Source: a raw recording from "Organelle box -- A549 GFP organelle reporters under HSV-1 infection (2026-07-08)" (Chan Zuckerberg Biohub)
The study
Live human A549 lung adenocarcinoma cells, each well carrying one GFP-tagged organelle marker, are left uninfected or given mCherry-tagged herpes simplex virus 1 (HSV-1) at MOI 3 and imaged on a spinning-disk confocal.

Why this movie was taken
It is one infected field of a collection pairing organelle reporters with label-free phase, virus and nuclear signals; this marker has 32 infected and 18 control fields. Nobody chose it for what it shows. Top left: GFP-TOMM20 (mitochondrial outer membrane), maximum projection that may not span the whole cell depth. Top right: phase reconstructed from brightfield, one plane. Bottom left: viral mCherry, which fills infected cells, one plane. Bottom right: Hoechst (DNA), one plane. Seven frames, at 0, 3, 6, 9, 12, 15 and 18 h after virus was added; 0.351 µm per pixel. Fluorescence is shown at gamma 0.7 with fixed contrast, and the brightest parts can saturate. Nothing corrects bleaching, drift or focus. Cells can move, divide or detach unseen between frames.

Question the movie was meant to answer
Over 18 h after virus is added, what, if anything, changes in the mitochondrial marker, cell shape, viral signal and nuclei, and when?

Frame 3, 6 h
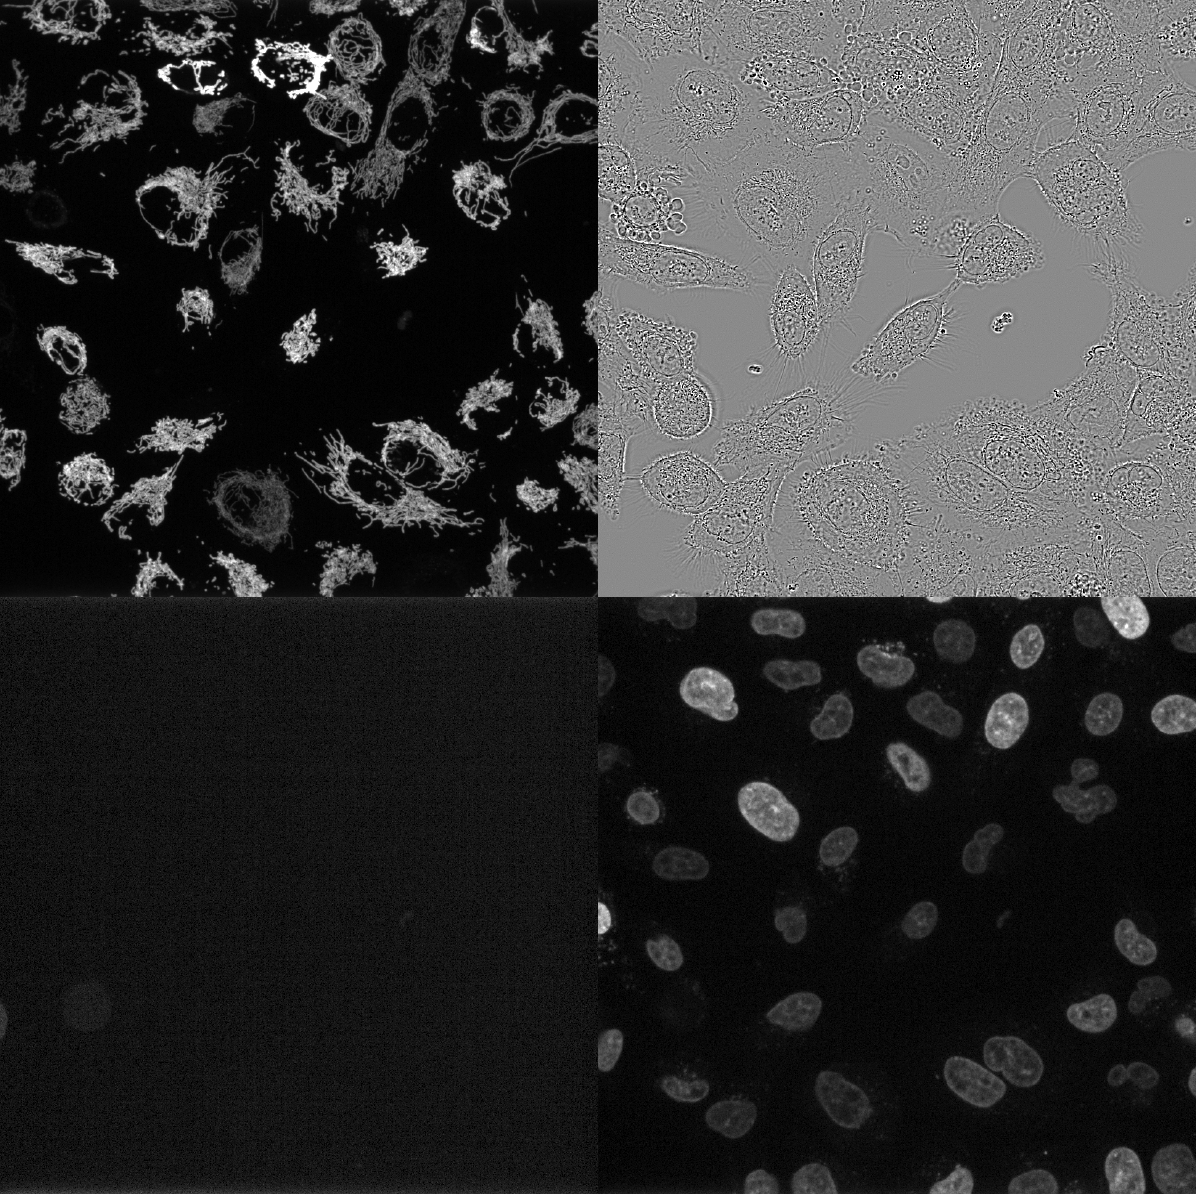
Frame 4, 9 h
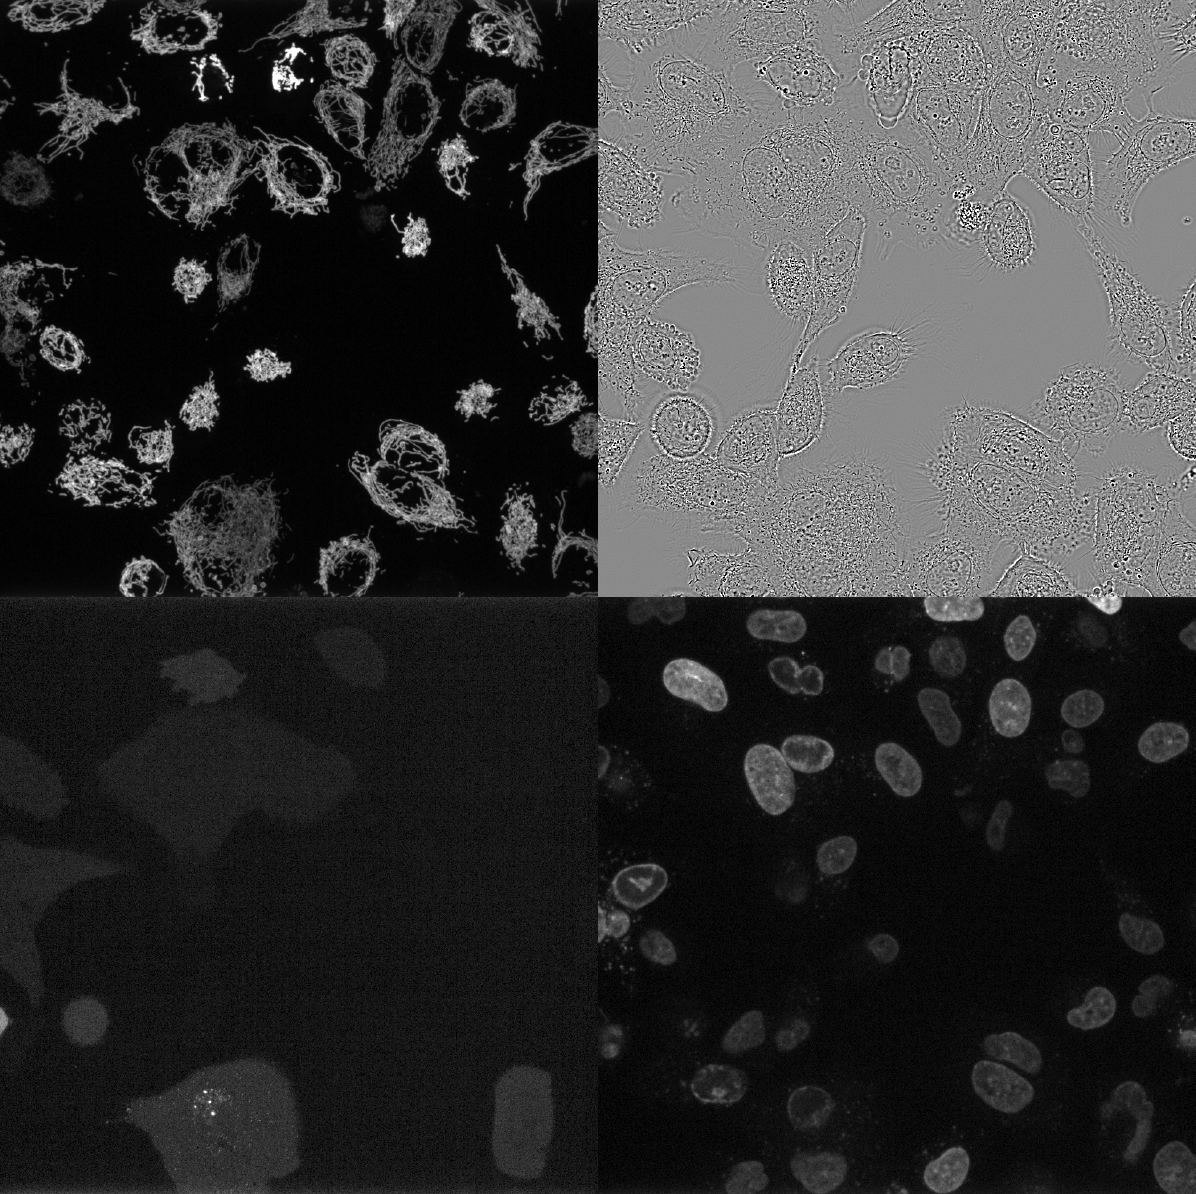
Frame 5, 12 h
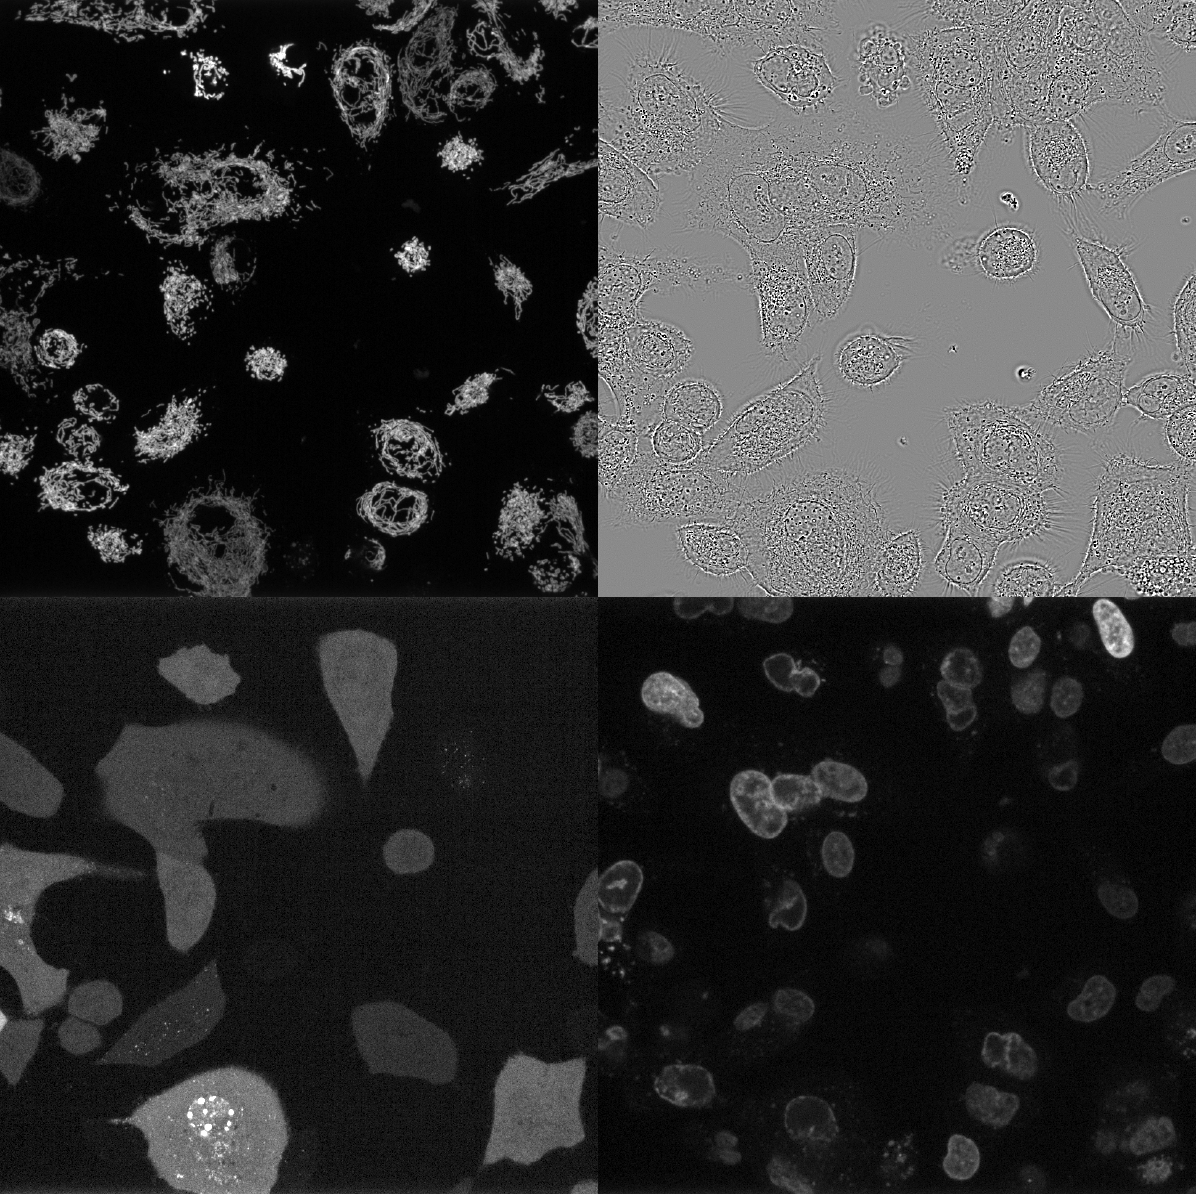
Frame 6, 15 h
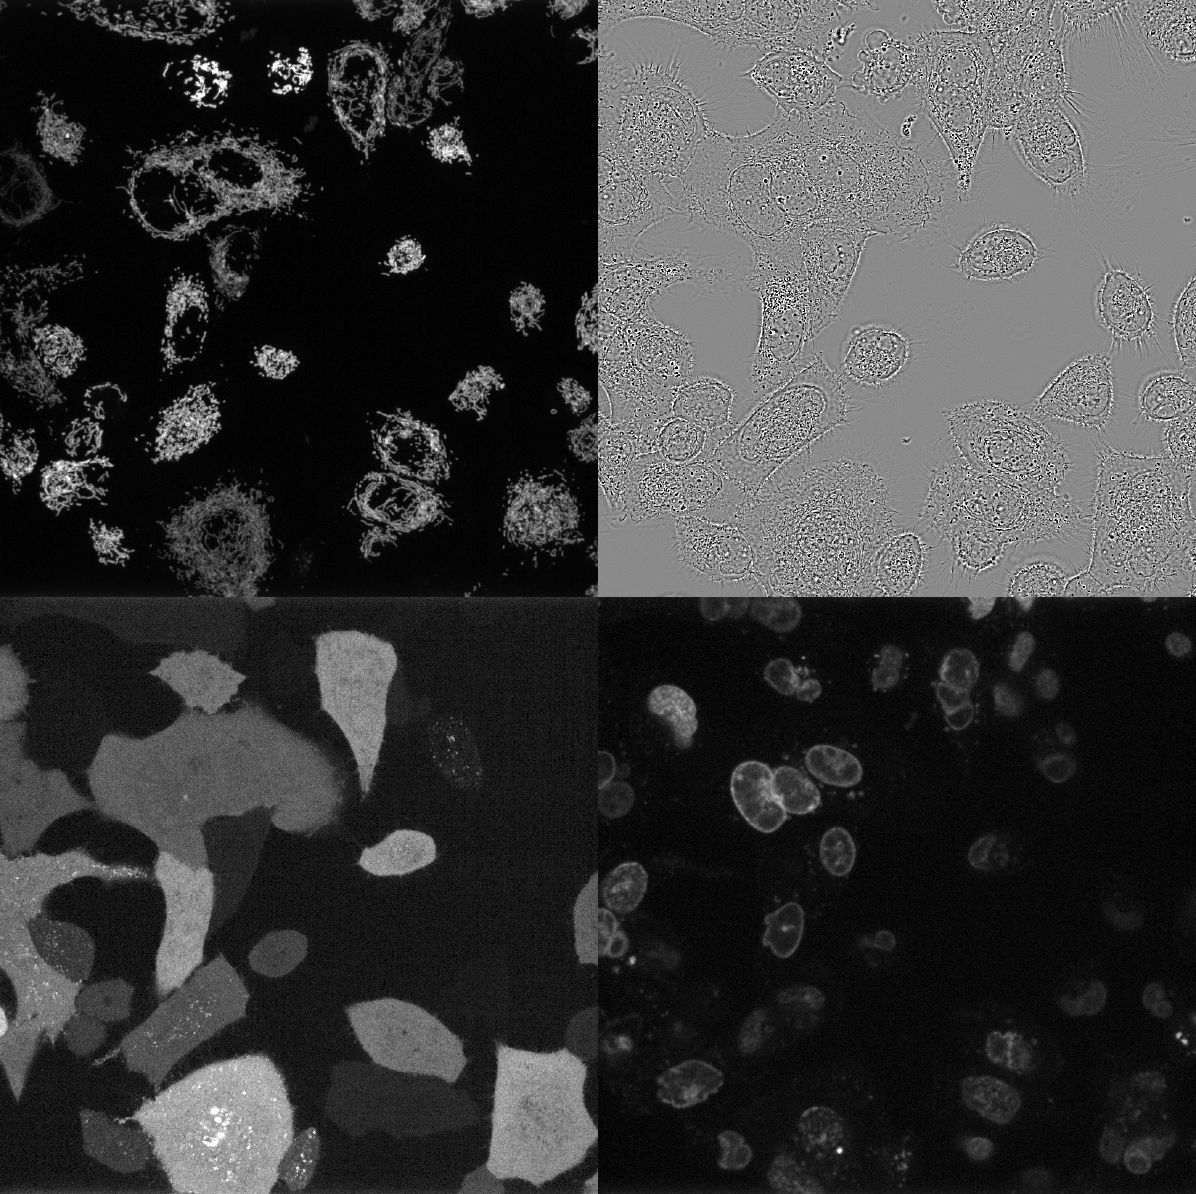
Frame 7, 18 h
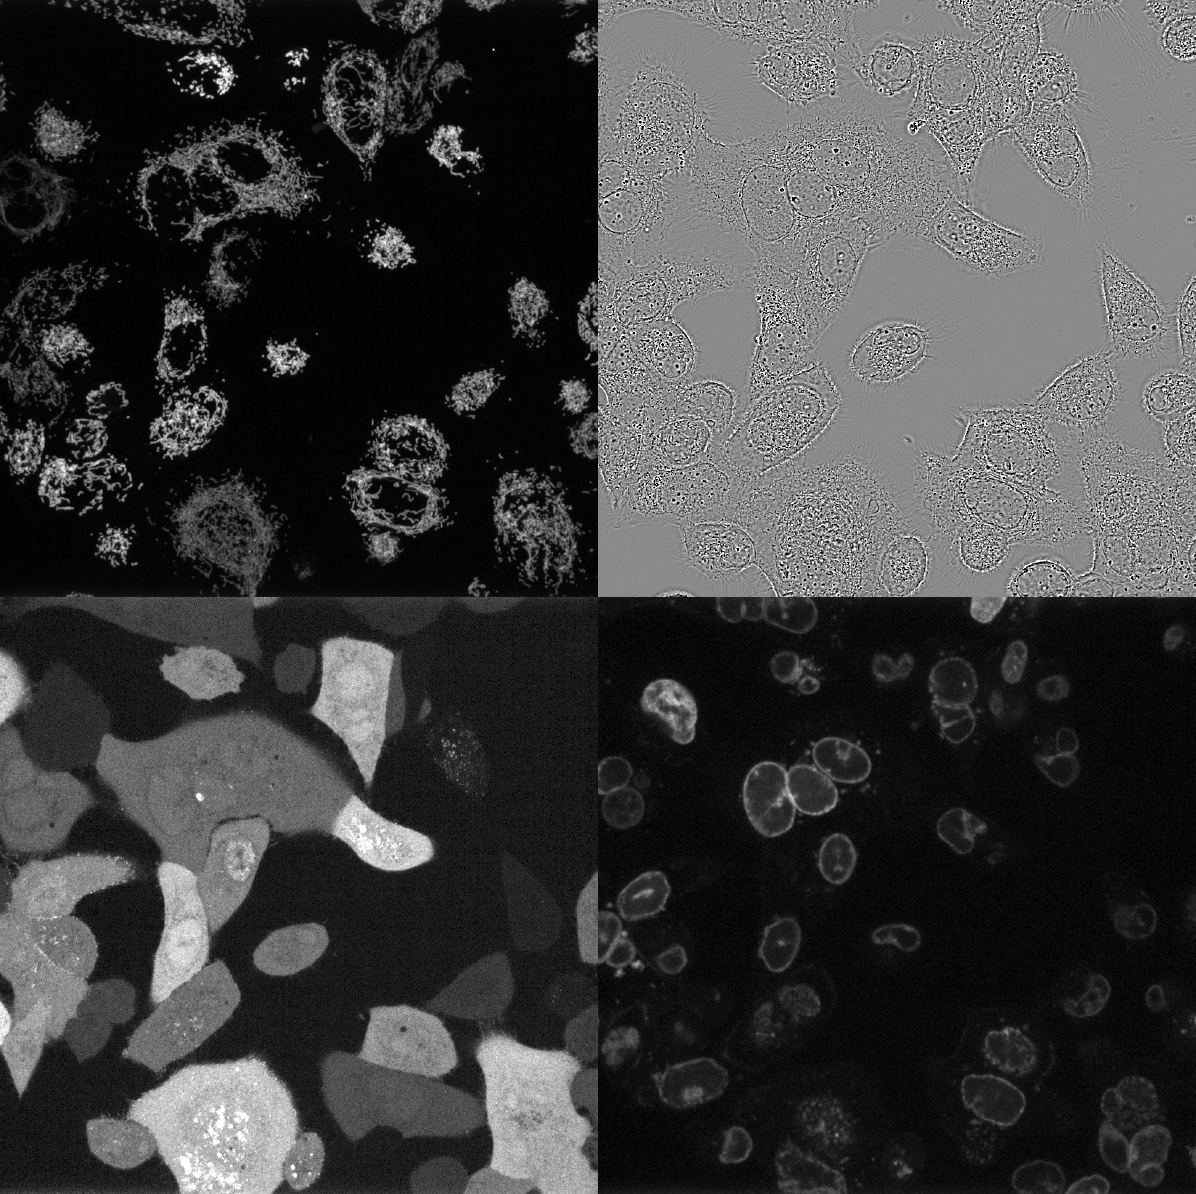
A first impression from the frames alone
Infected-type chromatin remodelling without, or well ahead of, visible viral reporter. Seen: the flat cell has rimmed chromatin from 9 h but its mCherry stays at background through 18 h, and the cell under the patch already has a rim while weakly positive at 15 h. Known: HSV-1 replication compartments push chromatin to the nuclear edge. Inference: either the reporter is uncoupled from replication (promoter timing, reporter-defective genomes, poor late protein output), or the flat cell is stalled after remodelling. A non-viral rim is possible but less likely, because control nuclei at 18 h lack it.

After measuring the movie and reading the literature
Infected-looking nucleus in a cell lacking virus reporter
In cultures given a red-glowing herpes virus, one flat cell's nucleus took on the DNA-at-the-edge look of infection by 9 hours and then swelled, yet through 18 hours that one cell stayed about as dark in the red channel as empty background while most of its neighbours lit up.

What could not be tested comes first: no viral DNA or protein was stained, mCherry is one slice, and the record does not name the reporter's promoter. Infection of the cell below and the cause of its darkness are inferred.

HSV-1 replication compartments push host chromatin to the nuclear edge. The first reader saw that look in one cell without viral mCherry, and in a second where it seemed to lead the reporter. The first holds; the second does not.

One clear cell in four infected movies shows the mismatch. Its Hoechst rim-to-centre ratio goes from 0.78 at 6 h to 1.52, 1.67, 1.51 and 2.09 at 9-18 h while its nucleus grows from 155 to 375 µm². mCherry over the nucleus matches cell-free patches. Its mitochondrial territory is 0-2 grey levels above them, so a trace is possible, but at 18 h that is 9.8 against 8.7 in linear units where positive pixels sit near 73. Phase and TOMM20 show an attached cell in the dark gap. None of 310 control nucleus-frames passes 1.5, including 72 dim ones. Two of the cell's four scores barely pass, and it moved about 12 µm between 6 and 9 h and between 9 and 12 h, so identity there is inferred.

The cell under the three-nucleus patch has no rim at 12 h; at 15 h it scores 1.56 with mCherry already 36 against 21. The onsets coincide at this sampling.

A general lead of chromatin over reporter came out against: of 47 tracks with an observed rim onset, reporter was first in 28, same frame in 16, rim first in 3, none clean. The rim score is insensitive, missing 173 of 262 reporter-positive nucleus-frames, so this tally leans toward reporter first. It also gave two unexplained positives at 3 h.

I put about 65% on infection with replication compartments and little or no reporter output. Reporter loss or silencing fits slightly better than a stall, because remodelling came early and enlargement continued. Non-viral change (20%), slice or focus (10%) and linking error (5%) remain. Projection cannot explain it, since both key channels are single slices; display compression could hide only faint mCherry.

There is no source paper. In the nearest study opened, PMC12153267, Venus-negative cells were on average genome-poor, with copies rising 57.8-fold by fraction f3. What is left as new is a single live example of advanced nuclear remodelling without clear reporter, which a mutated reporter would make ordinary. Scoring all 32 infected and 18 control fields, then staining ICP8 and viral DNA in such cells, would decide it.

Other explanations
1. Reporter-lost or silenced genome replicating otherwise normally: about 30% (inside the 65%). For: one of only 5 rim-positive nuclei of 29 at 9 h, still dark 9 h later. Against: no genotype data.
2. Stall, or reporter stage not reached: about 25% (inside the 65%). For: HSV-1 output varies strongly between cells. Against: nucleus still enlarging at 18 h; in most scored tracks reporter is seen before or with the rim (44 of 47), subject to the score's insensitivity.
3. Very slow or weak reporter: about 10% (inside the 65%). For: 0-2 grey excess. Against: not clearly above background by 18 h.
4. Non-viral or bystander chromatin change: about 20%. For: no viral marker; Hoechst dims early. Against: 0 of 310 control nucleus-frames; nucleus swells and cell stays attached.
5. Slice or focus effect: about 10%. For: Hoechst and mCherry are single slices and the record does not say they share one z. Against: nucleus sharp, mCherry fills nuclei of flat neighbours; 72 dim control nucleus-frames stay at or below 1.46.
6. Different cells linked as one: about 5%. For: two 33-px moves. Against: same look throughout; even if wrong, 12-18 h is one nearly still rim-positive dark nucleus.

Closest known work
Nearest, PMC12153267 (opened, passages): HSV-1 with Venus on late protein Us11, HeLa, MOI 5, sorted by fluorescence. Same: reporter-negative and low cells in an infected culture, compared with viral genome load. Differs: bulk fractions, no live chromatin; genome copies rise 57.8-fold from Venus-negative f1 to f3, so reporter-negative cells are on average genome-poor, and f3 is low, not negative. Left as new: one live cell pairing infection-type nuclear remodelling with no clear reporter.
PMC6832731 (opened, passages): EYFP-ICP4 HSV-1 with Hoechst, live Vero; marginalisation concurrent with compartment growth, nuclear volume up at 12-16 h. Same chromatin change; the live cells described carry the reporter.
PMC6570482 (opened, passages): ICP4-YFP, fibroblasts; ICP4-negative cells read as abortive. ICP4+ cells with nuclear IRF3 and diffuse ICP4 lack compartments.
PMC10901367 (opened, passages): dual reporter in neurons; many early-positive cells never turn late-positive. No chromatin readout.
PMC7948757 (opened, passages): ICP0/gC two-colour staging; a late-only reporter would leave earlier stages dark.
PMC5138200 (opened, passages): mCherry HSV-1 under CMV promoter with Hoechst; genomes expressed per cell.
PMC10374626 (opened, passages): HSV-1 protein heterogeneity.
PMC5473834, PMC5378911 (abstracts only): chromatin marginalisation.

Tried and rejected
'Chromatin remodelling generally precedes reporter': not supported, 28 reporter first, 16 same frame, 3 rim first at threshold 1.5; 28, 18 and 4 at 1.4. Nearest-neighbour links over 3 h, incomplete, with an insensitive rim score.
'Cell under the patch remodels well ahead': rejected, same-frame onset.
C2_5 nucleus (507,488): rejected as reporter-negative, about 24 against 20-21 outside at 15 h.
C2_5 bilobed nucleus: marginal; 1.84 and 1.52 at 15 and 18 h after 1.2 earlier.
Main nucleus (455,91): marginal, a single 18 h score of 1.61.
B2_4 round nuclei at 3 h: ratios 1.56 and 1.63 with no reporter, not scored again, reporter by 15 h; false positives or very early change.
Main cell with puncta (465,178): rim 2.83 at 12 h with mCherry puncta, so reporter-positive.
False rim from dim Hoechst: not supported by dim controls.
Projection or averaging: Hoechst and mCherry are single slices, so projection cannot make the rim or hide the reporter; TOMM20, a maximum projection, was used only for cell outline. Size reduction, 8-bit gamma display and black-point clipping could hide a trace of mCherry but apply equally to controls and neighbours. Three-hour sampling can hide which onset came first.

